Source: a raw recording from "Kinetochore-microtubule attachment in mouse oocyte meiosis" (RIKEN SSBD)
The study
The authors ask how the stability of attachments between kinetochores and microtubules is regulated in space and time during meiosis I in mouse oocytes, considering kinases, phosphatases and the kinetochore protein BubR1.

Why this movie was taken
It is one of a set of oocytes expressing mEGFP-BubR1, either wild type or a mutant (the archive names 3A), filmed so that the versions can be compared. Which version this oocyte had is not recorded, and "CAD" in the file name is not explained. Left panel: confocal fluorescence, maximum projection of 17 planes 1.5 µm apart, so depth is lost; green is mEGFP-BubR1, magenta is H2B-mCherry (chromosomes). Right panel: transmitted light, middle plane only. Field about 30 µm; 65 frames about 15 min apart, 0 to 958.5 min; 16 frames are missing and black. The stage at the first frame is not recorded. Whole-field jumps are probably microscope re-centring. Images are smoothed, gamma 0.8, with one fixed contrast per channel for this movie; a weak channel may show mostly background, and bleaching is uncorrected.

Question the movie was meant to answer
Where is this BubR1 in the oocyte, how does its signal change over time, and how do the chromosomes behave meanwhile?

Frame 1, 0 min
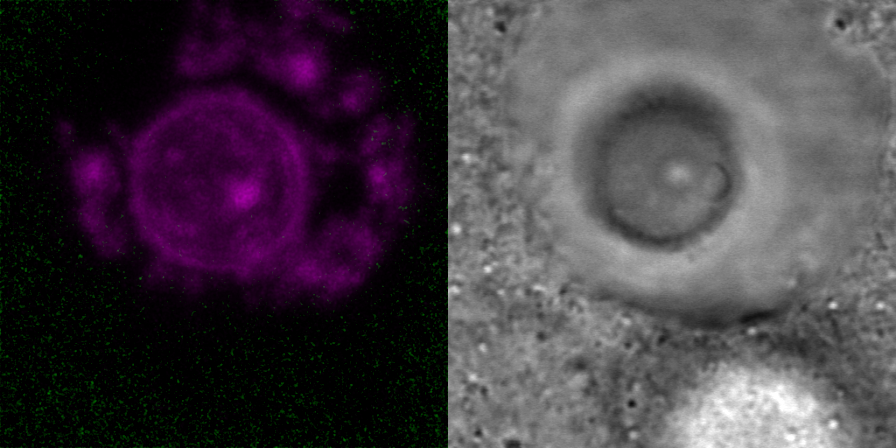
The oocyte is still in prophase I, with its germinal vesicle (the large oocyte nucleus) intact: the smooth nucleoplasm sits clear of the granular cytoplasm and encloses one large, dense nucleolus. H2B-mCherry marks chromatin wrapped around that nucleolus as a shell, with further diffuse clumps spread through the nucleus. This resembles the "surrounded nucleolus" arrangement of fully grown, largely transcriptionally silent oocytes. The brightest foci are probably clustered pericentromeric heterochromatin. No separate condensed bivalents can be made out.

When meiosis resumes, Cdk1 activity normally dismantles the nuclear envelope and the nucleolus, and 20 bivalents condense. Mouse oocytes lack centrioles, so many microtubule-organizing centres build the spindle, and kinetochores spend hours gaining stable attachments before homologues separate and a polar body forms. BubR1 serves the spindle checkpoint and, in other work, brings PP2A-B56 phosphatase to kinetochores, opposing Aurora kinases that destabilize attachments. The experiment asks whether this BubR1 version reaches kinetochores, and whether chromosomes align and segregate with it.

For now mEGFP-BubR1 gives only sparse speckle near background, with no kinetochore foci. The speckle is slightly denser over cytoplasm than nucleus, which could mean nuclear exclusion or merely autofluorescence. Without a spindle, kinetochores have no microtubules to engage, so this frame cannot distinguish wild type from mutant.

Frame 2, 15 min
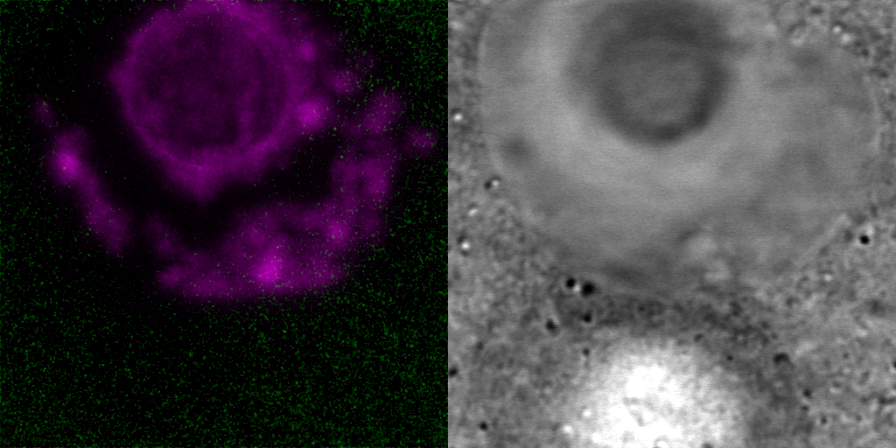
The germinal vesicle still stands: smooth nucleoplasm continues to exclude cytoplasmic granules, so there is no clear sign that the envelope has opened. Inside it, the nucleolus and its H2B-mCherry chromatin shell have shifted several micrometres, widening the gap to the lower nuclear border. The outer chromatin did not follow but stayed as an arc along that border, so stage or oocyte drift alone cannot explain the change. The nucleus may have rolled, or the nucleolus may have moved within it, perhaps pushed by actin-driven cytoplasmic agitation known from other oocytes.

This arrangement refines the first note: much of the non-nucleolar chromatin lies near the nuclear periphery rather than being spread throughout. The nucleolus has a softer outline but a similar size, so a change of focal plane is likelier than disassembly. The lower nuclear border also looks softer and uneven, which could be early envelope undulation or a tilted nucleus. mEGFP-BubR1 remains speckle near background, without kinetochore foci.

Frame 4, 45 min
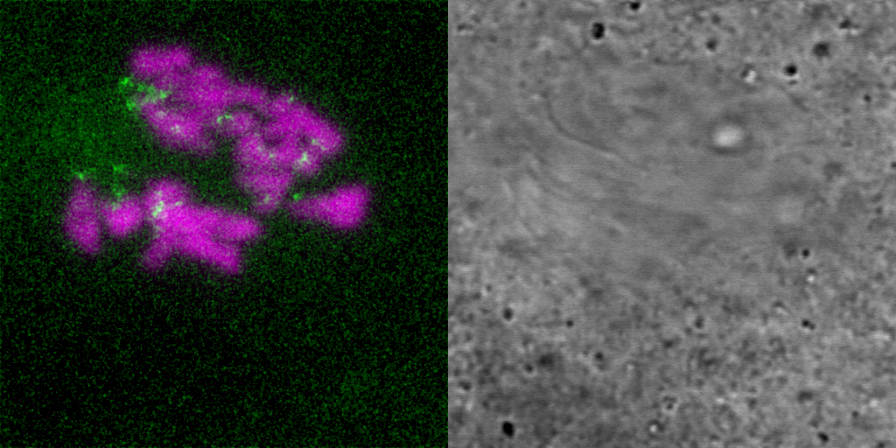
The oocyte has resumed meiosis: its nuclear envelope has broken down, and by 30 min the smooth germinal vesicle has given way to an irregular clear area with no sharp border. By 45 min the nucleolus and its chromatin shell are gone, and curved lines in the clearing are probably folded envelope remnants. The softened nucleolus at 15 min, which I put down to focus, may have been starting to disassemble.

Chromatin gathers into a brighter network at 30 min, then resolves by 45 min into thick, compact bodies, consistent with bivalents condensing under rising Cdk1 activity. Some still overlap in the projection.

mEGFP-BubR1 first appears as haze among the chromatin, then as small foci and short arcs on or beside chromosomes, probably unattached kinetochores. This version can therefore reach kinetochores, although that alone does not identify it as wild type or mutant. Haze persists between the chromosome groups on one side, perhaps where a spindle is forming, but microtubules are unlabelled.

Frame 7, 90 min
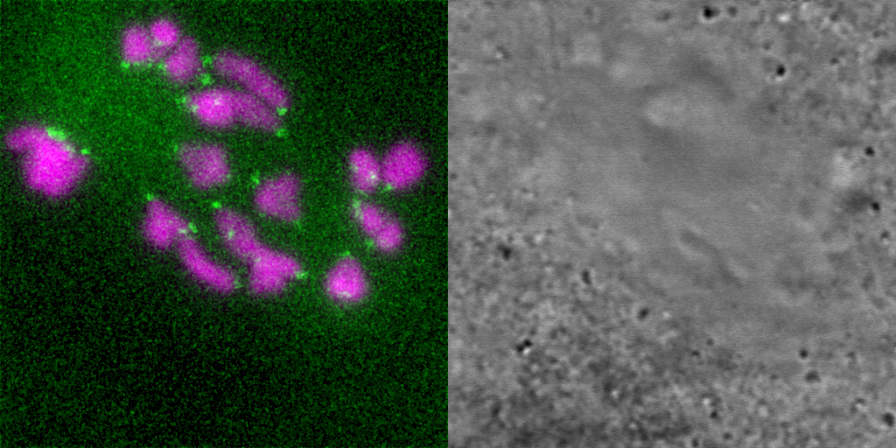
The oocyte has separated its condensed mass into individual bivalents and spread them around the granule-free zone, as expected of early prometaphase. About 15 H2B-mCherry bodies can be picked out, some rod-like and some compact, with overlap probably hiding the rest of the 20. Many lie in a loose, open arrangement, and one clump sits apart. In other mouse oocyte work, microtubules push chromosomes outward over a growing microtubule ball before they form a belt. That would fit here, but the spindle is unlabelled and the route between these frames was not captured.

mEGFP-BubR1 now forms discrete foci at the tips and edges of chromosomes, confirming kinetochore recruitment. Many foci face the shared interior, while some bivalents appear to carry one at each end, possibly as homologous kinetochores begin to turn apart. Persistent foci suggest immature attachments and an unsatisfied checkpoint. The haze has strengthened between and beside the chromosomes, probably an accumulating soluble or spindle-associated pool. No metaphase plate has formed.

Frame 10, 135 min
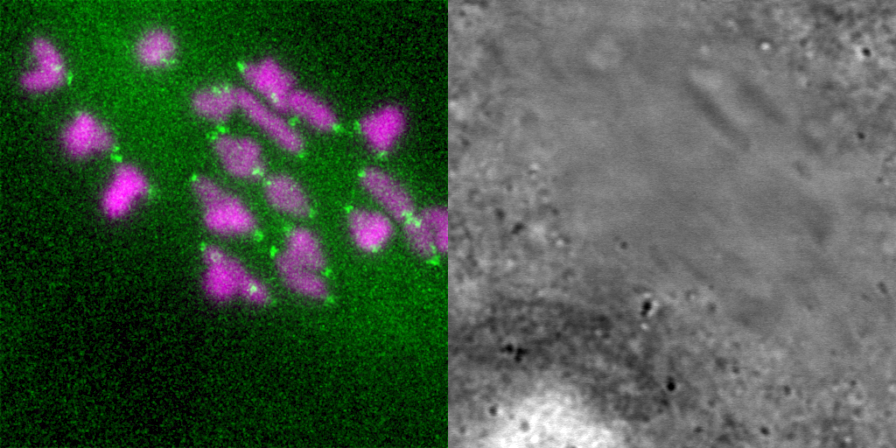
The oocyte is turning its bivalents towards a common axis, probably as a bipolar spindle takes shape around them. At 90 min they pointed in mixed directions. By 135 min many central bivalents lie roughly parallel, with mEGFP-BubR1 foci at opposite ends, supporting the earlier suggestion that homologous kinetochores were turning apart. Mouse chromosomes are telocentric, so their kinetochores sit at the tips. Several foci now lie just beyond the H2B-mCherry edge, as if pulled poleward, though labelled microtubules would be needed to confirm tension.

The diffuse mEGFP-BubR1 haze has extended along this same axis, to both sides of the central chromosomes, which favours a spindle-associated pool over a purely soluble one.

Congression is incomplete. The clump that sat apart has loosened into separate bodies, and chromosomes remain scattered on both sides of the central group. Foci are at least as bright as before, so BubR1 is not leaving kinetochores. Biorientation thus seems to be starting while attachments are still immature, although brighter foci could also reflect continued expression.

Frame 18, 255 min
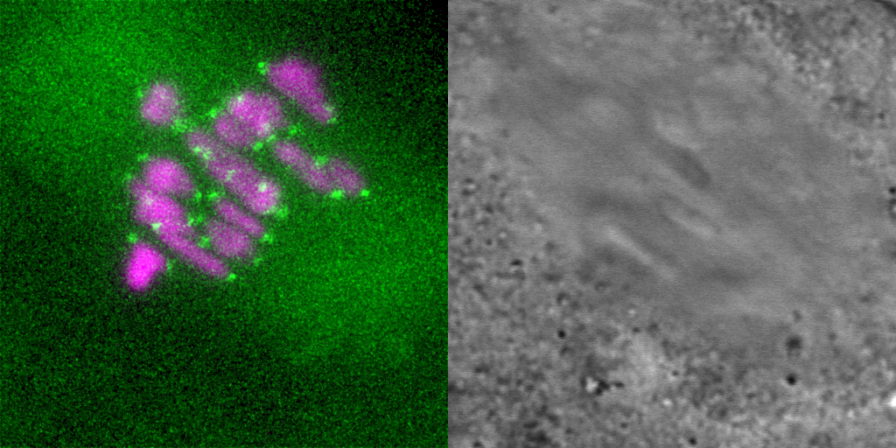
The oocyte is congressing its bivalents toward the spindle equator, but not smoothly. By 195 min most outlying bivalents on one side have joined the central group. At 210 min a rough belt spans the axis, with a few stragglers still on one poleward side. By 240 min it has loosened into two clusters with one straggler remaining, and by 255 min they have drawn into a compact, ragged plate. The remaining outlier, probably the same chromosome, now lies beside it. Such back-and-forth probably reflects kinetochores losing and remaking attachments, though rotation of the spindle in the projection could contribute.

Many bivalents now lie along the axis with mEGFP-BubR1 foci at opposite ends, so biorientation appears more widespread. Foci persist on both aligned and outlying chromosomes: alignment has not cleared this BubR1 from kinetochores. Its haze has strengthened into two broad lobes flanking the plate, matching an elongated granule-free zone with lengthwise streaks. This strengthens the case for a bipolar spindle holding a diffuse BubR1 pool. Homologues have not separated.

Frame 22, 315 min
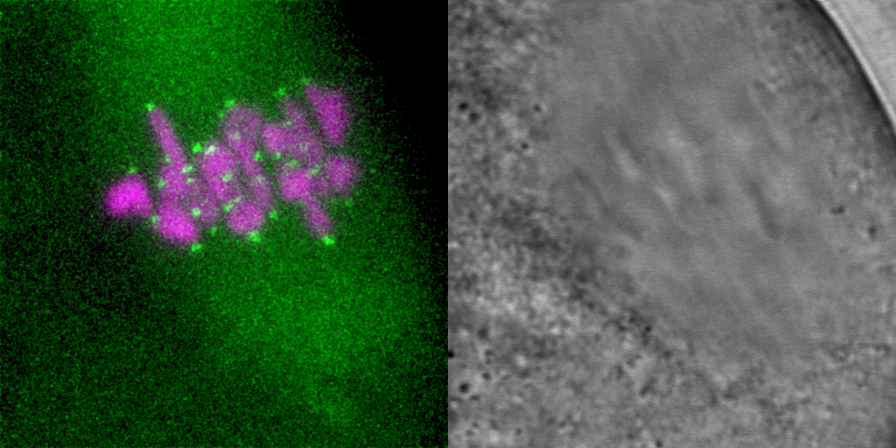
The oocyte finishes gathering its bivalents into a broad metaphase-like belt. The outlier beside the plate remains separate at 270 min, rejoins by 285 min while the belt is still bent and gappy, and by 315 min the row is more continuous. One compact, H2B-bright body remains at its edge, but level with the equator rather than toward a pole.

Several bivalents end in tapered tips capped by mEGFP-BubR1, and one reaches well poleward by 315 min. This probably reflects microtubule pulling against chiasmata, which still hold homologues together. Foci remain on aligned chromosomes, so congression has still not removed BubR1. Human oocytes also keep BUBR1 on the kinetochores of aligned metaphase I chromosomes (PMC5347135), so its presence here need not mean faulty attachments or unusual retention of a mutant version.

The plate and its flanking BubR1 haze rotate together, suggesting that the whole spindle turns. The gap between plate and cell edge also narrows by a few micrometres, which re-centring alone cannot explain. Spindle migration may be starting, although its flank, rather than a pole, faces the nearest cortex. No anaphase is visible.

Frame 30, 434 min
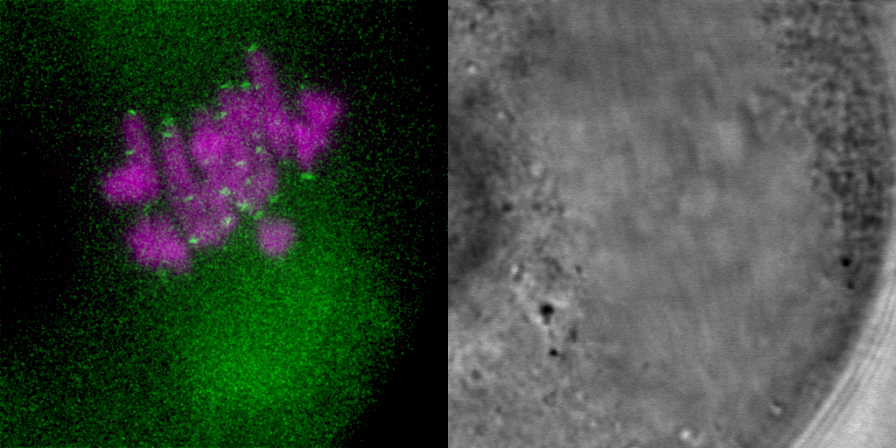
The oocyte loses the belt it had at 315 min: bivalents leave and rejoin the equator instead of settling. By 359 min the row has frayed, with one edge bivalent reaching toward one pole and a rounded body displaced toward the other. A clear gap opens beside that edge bivalent at 374 min, and two rounded bodies lie off the opposite side at 389 min. By 434 min the centre has packed together again, but at least one rounded body, perhaps a bivalent seen end-on, remains poleward. This scatter suggests that many attachments are still unstable, though tilting of the spindle could exaggerate it.

Small mEGFP-BubR1 foci persist at many tips but are mostly weaker than at 315 min. H2B and one haze lobe have dimmed too, so bleaching or depth may contribute, and BubR1 release cannot be inferred.

Granular cytoplasm now separates the spindle's flank from the nearest cortex, which weakens my suggestion of migration; rotation explains more. About 6.5 hours after envelope breakdown, no anaphase is visible, and this delay alone is not abnormal.

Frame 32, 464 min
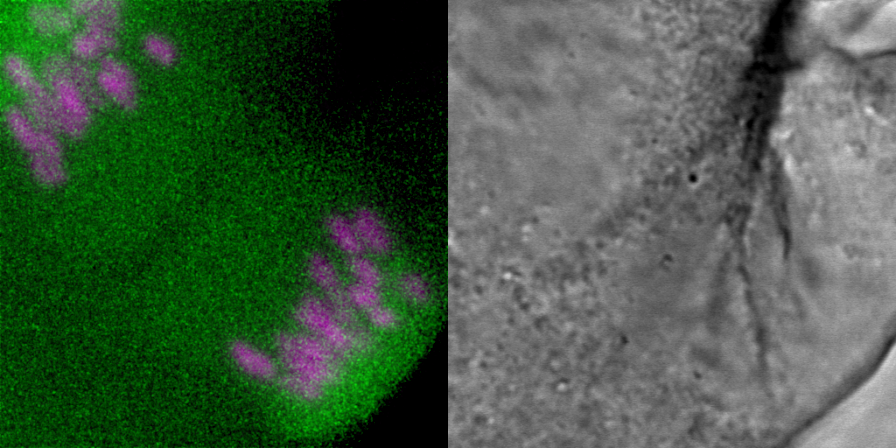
The oocyte has entered anaphase I and separated its homologues, about seven hours after envelope breakdown. At 449 min bivalents still form a ragged belt, with one rounded body poleward and mEGFP-BubR1 foci on the tips. By 464 min two groups of smaller H2B-mCherry bodies, probably dyads, lie at least 24 µm apart, centre to centre, with none visible between them. Separase has presumably cut arm cohesin after APC/C activation. One group is cut by the field edge, so equal segregation cannot be checked.

The kinetochore foci have vanished, while BubR1 haze persists, strongest poleward of both groups. Bleaching alone would not explain that, so BubR1 has probably left kinetochores as Cdk1 activity falls, though blur could hide faint remnants. Human oocytes likewise lose kinetochore BUBR1 at anaphase I onset (PMC5347135).

One group sits beneath the cortex, and a dark, folded notch enters between the groups, probably the furrow beginning polar body extrusion. My doubt about spindle migration was premature: one pole evidently lay near enough to the cortex. The late scatter did not prevent anaphase.

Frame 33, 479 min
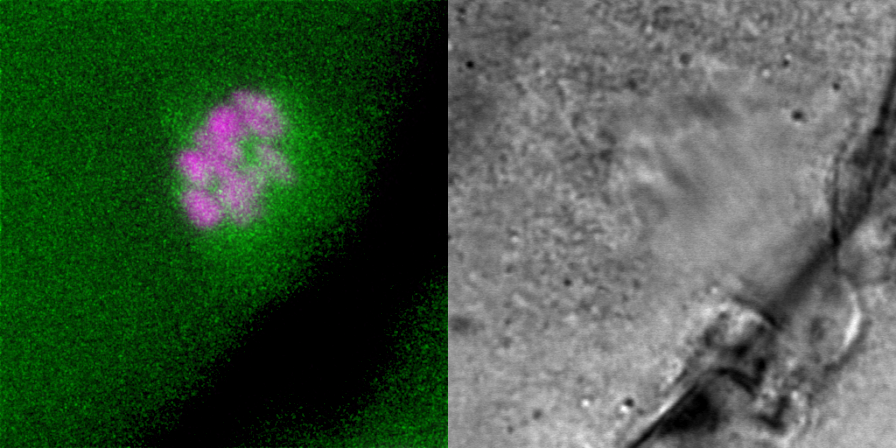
The oocyte is finishing anaphase I: one set of separated chromosomes has packed together. Dyads that were distinct and spread across a group about 13 µm long at 464 min now overlap in a mass roughly 10 by 7.5 µm, with a small central gap. Spindle-pole focusing in late anaphase could gather them this way, though a more end-on view would also shorten the mass.

Granular cytoplasm behind the mass suggests that this is the set kept by the oocyte. A granule-free zone, probably spindle remnant, runs from it to a folded cell edge, and weak BubR1 signal reappears across a dark gap. This would fit a polar body being cut off, but the field has shifted, the sister set is out of view and a neighbouring cell is possible, so neither completed cytokinesis nor equal segregation can be confirmed.

mEGFP-BubR1 forms haze around the mass, stronger toward the edge, with no clear kinetochore foci. Their absence in a second frame strengthens the case for release at anaphase.

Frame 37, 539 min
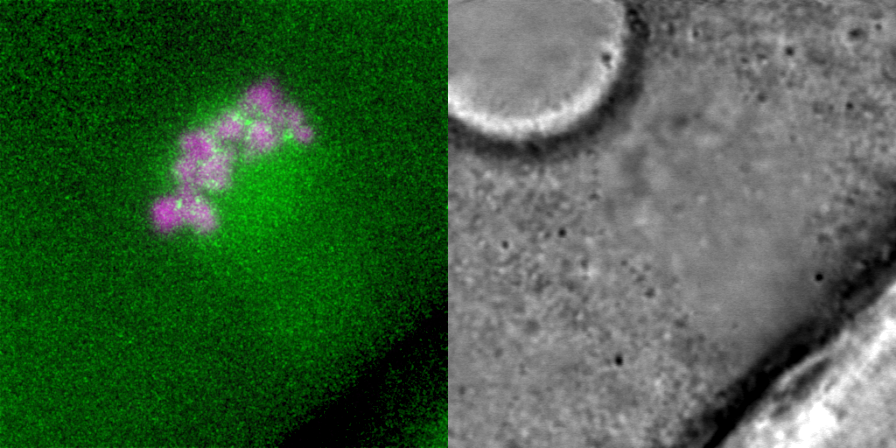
The oocyte has passed straight from meiosis I toward meiosis II: its retained chromosomes first pack tighter, then spread apart and recruit BubR1 again. At 494 min they form a denser mass about 9 by 6 µm, with haze but no clear kinetochore foci. By 539 min roughly ten H2B-mCherry bodies, probably dyads with others overlapping, form a loose band about 13 µm long. No nucleus is visible around them, as expected when Cdk1 activity rises again without an interphase.

Small mEGFP-BubR1 foci now dot this band, so release at anaphase was reversible. They probably mark kinetochores whose attachments are being rebuilt.

BubR1 haze is strongest on the cortex-facing side of the chromosomes, overlapping the granule-free zone. A second spindle may be forming there, or the old one persisting; without a microtubule label these cannot be separated. The cell edge is smooth in this view, but the sister set is not visible, so polar body completion remains unconfirmed. A large, clear round body lies in the cytoplasm nearby. A similar body sat out of focus beside the nucleus from the start, so it is probably not new; it may be a vacuole, or an oil droplet left by injection.

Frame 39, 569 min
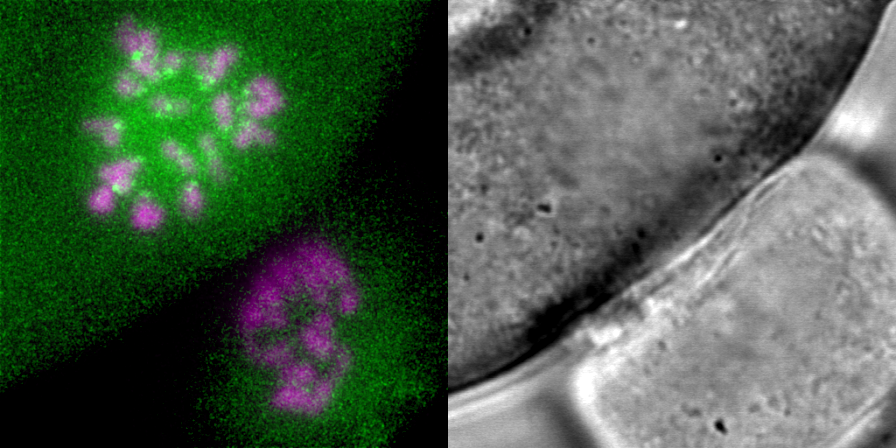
The oocyte has cut off a first polar body and moved into a prometaphase-like state of meiosis II. A separate, smooth-edged cell with folded membrane along the contact now lies against its cortex, carrying the missing H2B-mCherry set. This makes a neighbouring oocyte unlikely and largely settles my doubt about extrusion, although a residual bridge could be hidden.

The retained chromosomes have opened from a band into a ring about 14 µm across, with some bodies inside it. Roughly 15 or more can be picked out, too overlapped to show whether segregation was equal. mEGFP-BubR1 foci on them are more numerous and brighter than at 539 min, consistent with kinetochores that still lack stable attachments. BubR1 haze now concentrates within the ring, as in early meiosis I, which favours a new spindle assembling over persistence of the old one.

The polar body's chromatin forms a lobed mass with no BubR1 foci, so its kinetochores are probably not re-engaging the checkpoint, though blur could hide weak ones.

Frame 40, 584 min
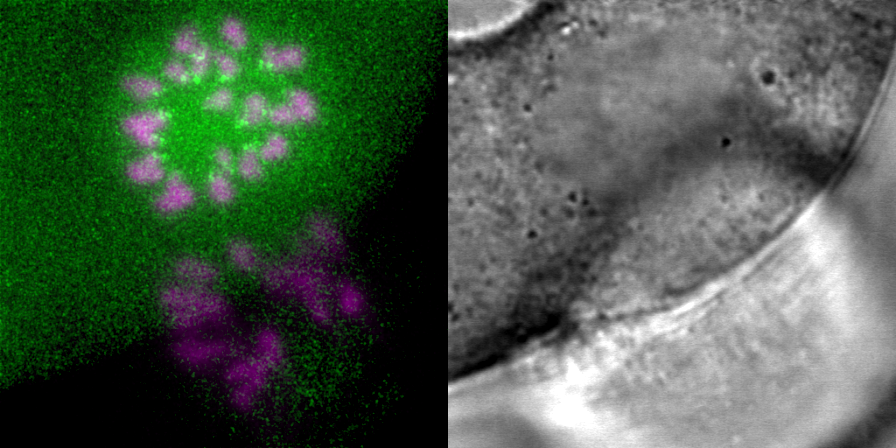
The oocyte has arranged its retained chromosomes as a prometaphase II rosette, with kinetochores facing the presumed new spindle. The loose ring at 569 min is now rounder, about 13 µm across, and roughly 17 separate H2B-mCherry bodies can be picked out; that is compatible with 20 dyads if some overlap. Many bodies point outward, with mEGFP-BubR1 foci on their inner ends. This is the geometry expected if microtubules hold the telocentric kinetochore ends while arms are pushed outward. BubR1 haze has strengthened inside the ring, supporting spindle assembly, while persistent foci suggest that attachments remain immature. No metaphase plate has formed, although the ring could partly be a plate seen end-on.

The polar body's chromatin has separated into dimmer clumps, still without BubR1 foci. Some now overlap the oocyte in projection, and a pale, lens-shaped area lies inside its edge. The polar body has probably slid partly above or below the oocyte as the pair rotated, rather than re-fusing with it.

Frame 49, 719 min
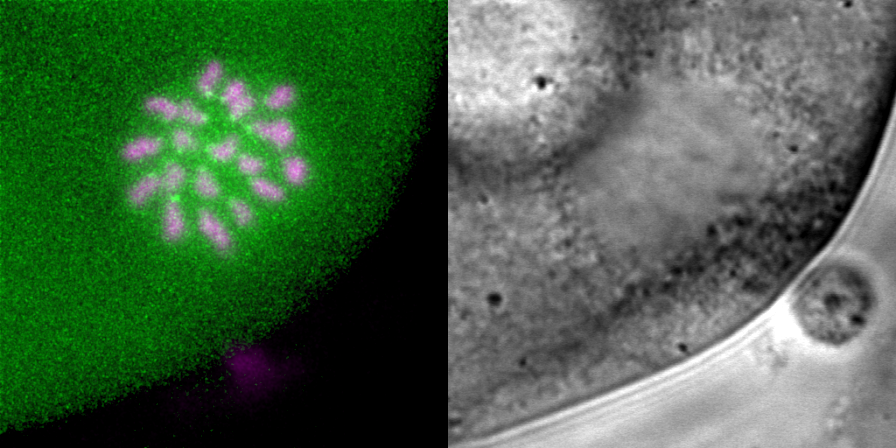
The oocyte converts its prometaphase II ring into what is probably a metaphase II plate seen end-on, after the spindle has turned. At 614 min the ring breaks up and mEGFP-BubR1 haze spreads into two lobes on opposite sides of the chromosomes, as expected if the new bipolar spindle is briefly seen partly from the side. By 629 min the lobes have faded, chromosomes occupy the formerly open centre, and through 719 min they hold an evenly spaced disc about 12 µm across, with outer arms pointing outward. About 18 H2B-mCherry bodies can be separated, close to the expected 20 dyads, although overlap prevents a test of equal segregation. With no second anaphase visible, this fits the metaphase II arrest normally maintained by Emi2, but a side view would be needed to confirm alignment.

Kinetochore mEGFP-BubR1 is clearest at 614 min, weakens by 644 min and leaves only a few foci by 719 min, while cytoplasmic signal rises. Bleaching therefore explains this poorly; stabilizing attachments may be releasing BubR1, although brighter haze could mask weak foci. In other mouse oocytes, attachments become stable at the end of prometaphase II (PMC6680117).

The polar body's chromatin breaks into clumps spread over more than 15 µm between 629 and 674 min, with no BubR1 foci, then mostly leaves view. Its chromosomes are evidently not held together by a compact spindle. A roughly 5 µm round body outside the oocyte lacks detectable H2B, so it is not the chromatin-bearing polar body.

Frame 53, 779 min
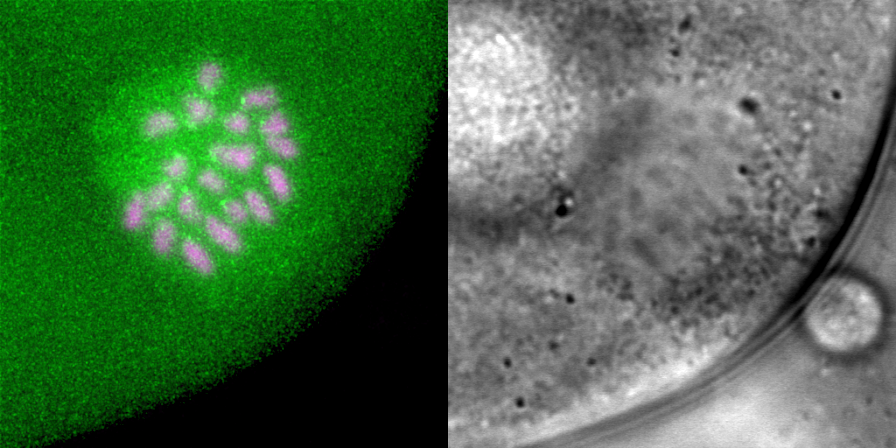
The oocyte keeps its chromosomes in what looks like metaphase II arrest while the spindle probably tilts, which strengthens the reading of the disc as a plate seen end-on. By 764 min mEGFP-BubR1 haze again extends beyond the chromosomes on two opposite sides, as it briefly did at 614 min. By 779 min one lobe is broader, the disc looks shorter along that direction, and many chromosomes near its edge point more nearly parallel. Those lobes are probably the two halves of the spindle coming partly into side view. Redistribution of BubR1 within a still spindle is less likely, because the chromosome pattern changes with it.

About 20 H2B-mCherry bodies can now be separated, matching the dyads expected after equal segregation in meiosis I, although overlap or single chromatids could mislead the count. They do not divide into two sets, so anaphase II has not begun.

Kinetochore foci remain as sparse as at 719 min, with a handful still distinct at 764 and 779 min. Most BubR1 release therefore came earlier, as the disc formed, and a few kinetochores keep some. The haze, which has strengthened, could mask fainter foci.

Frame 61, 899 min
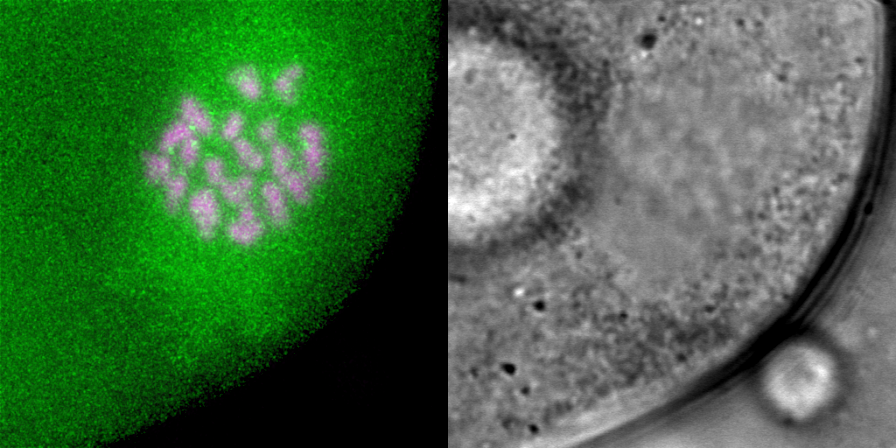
The oocyte still holds its chromosomes without starting a second anaphase, which fits metaphase II arrest, while its spindle keeps turning. At 779 min the mEGFP-BubR1 lobes flanked the chromosomes along one oblique axis; by 854 and 899 min they lie along a clearly different one, and many dyads have turned roughly with them. By 899 min the granule-free zone also extends past the chromosomes beneath one lobe. This supports a diffuse BubR1 pool carried by a rotating spindle.

The dyads stay well separated to 854 min, then crowd and overlap more by 899 min, with two bodies set apart toward one lobe. The group remains 10–12 µm across, so it has not turned into the narrow bar of a side-on plate. It is either only modestly tilted or loosely aligned along the spindle, so my plate reading remains unproven.

BubR1 foci stay sparse, with only a few faint spots among crowded chromosomes.

The small outside body lacks mEGFP as well as H2B, even in focus at 854 min, so it may be debris rather than an oocyte fragment.

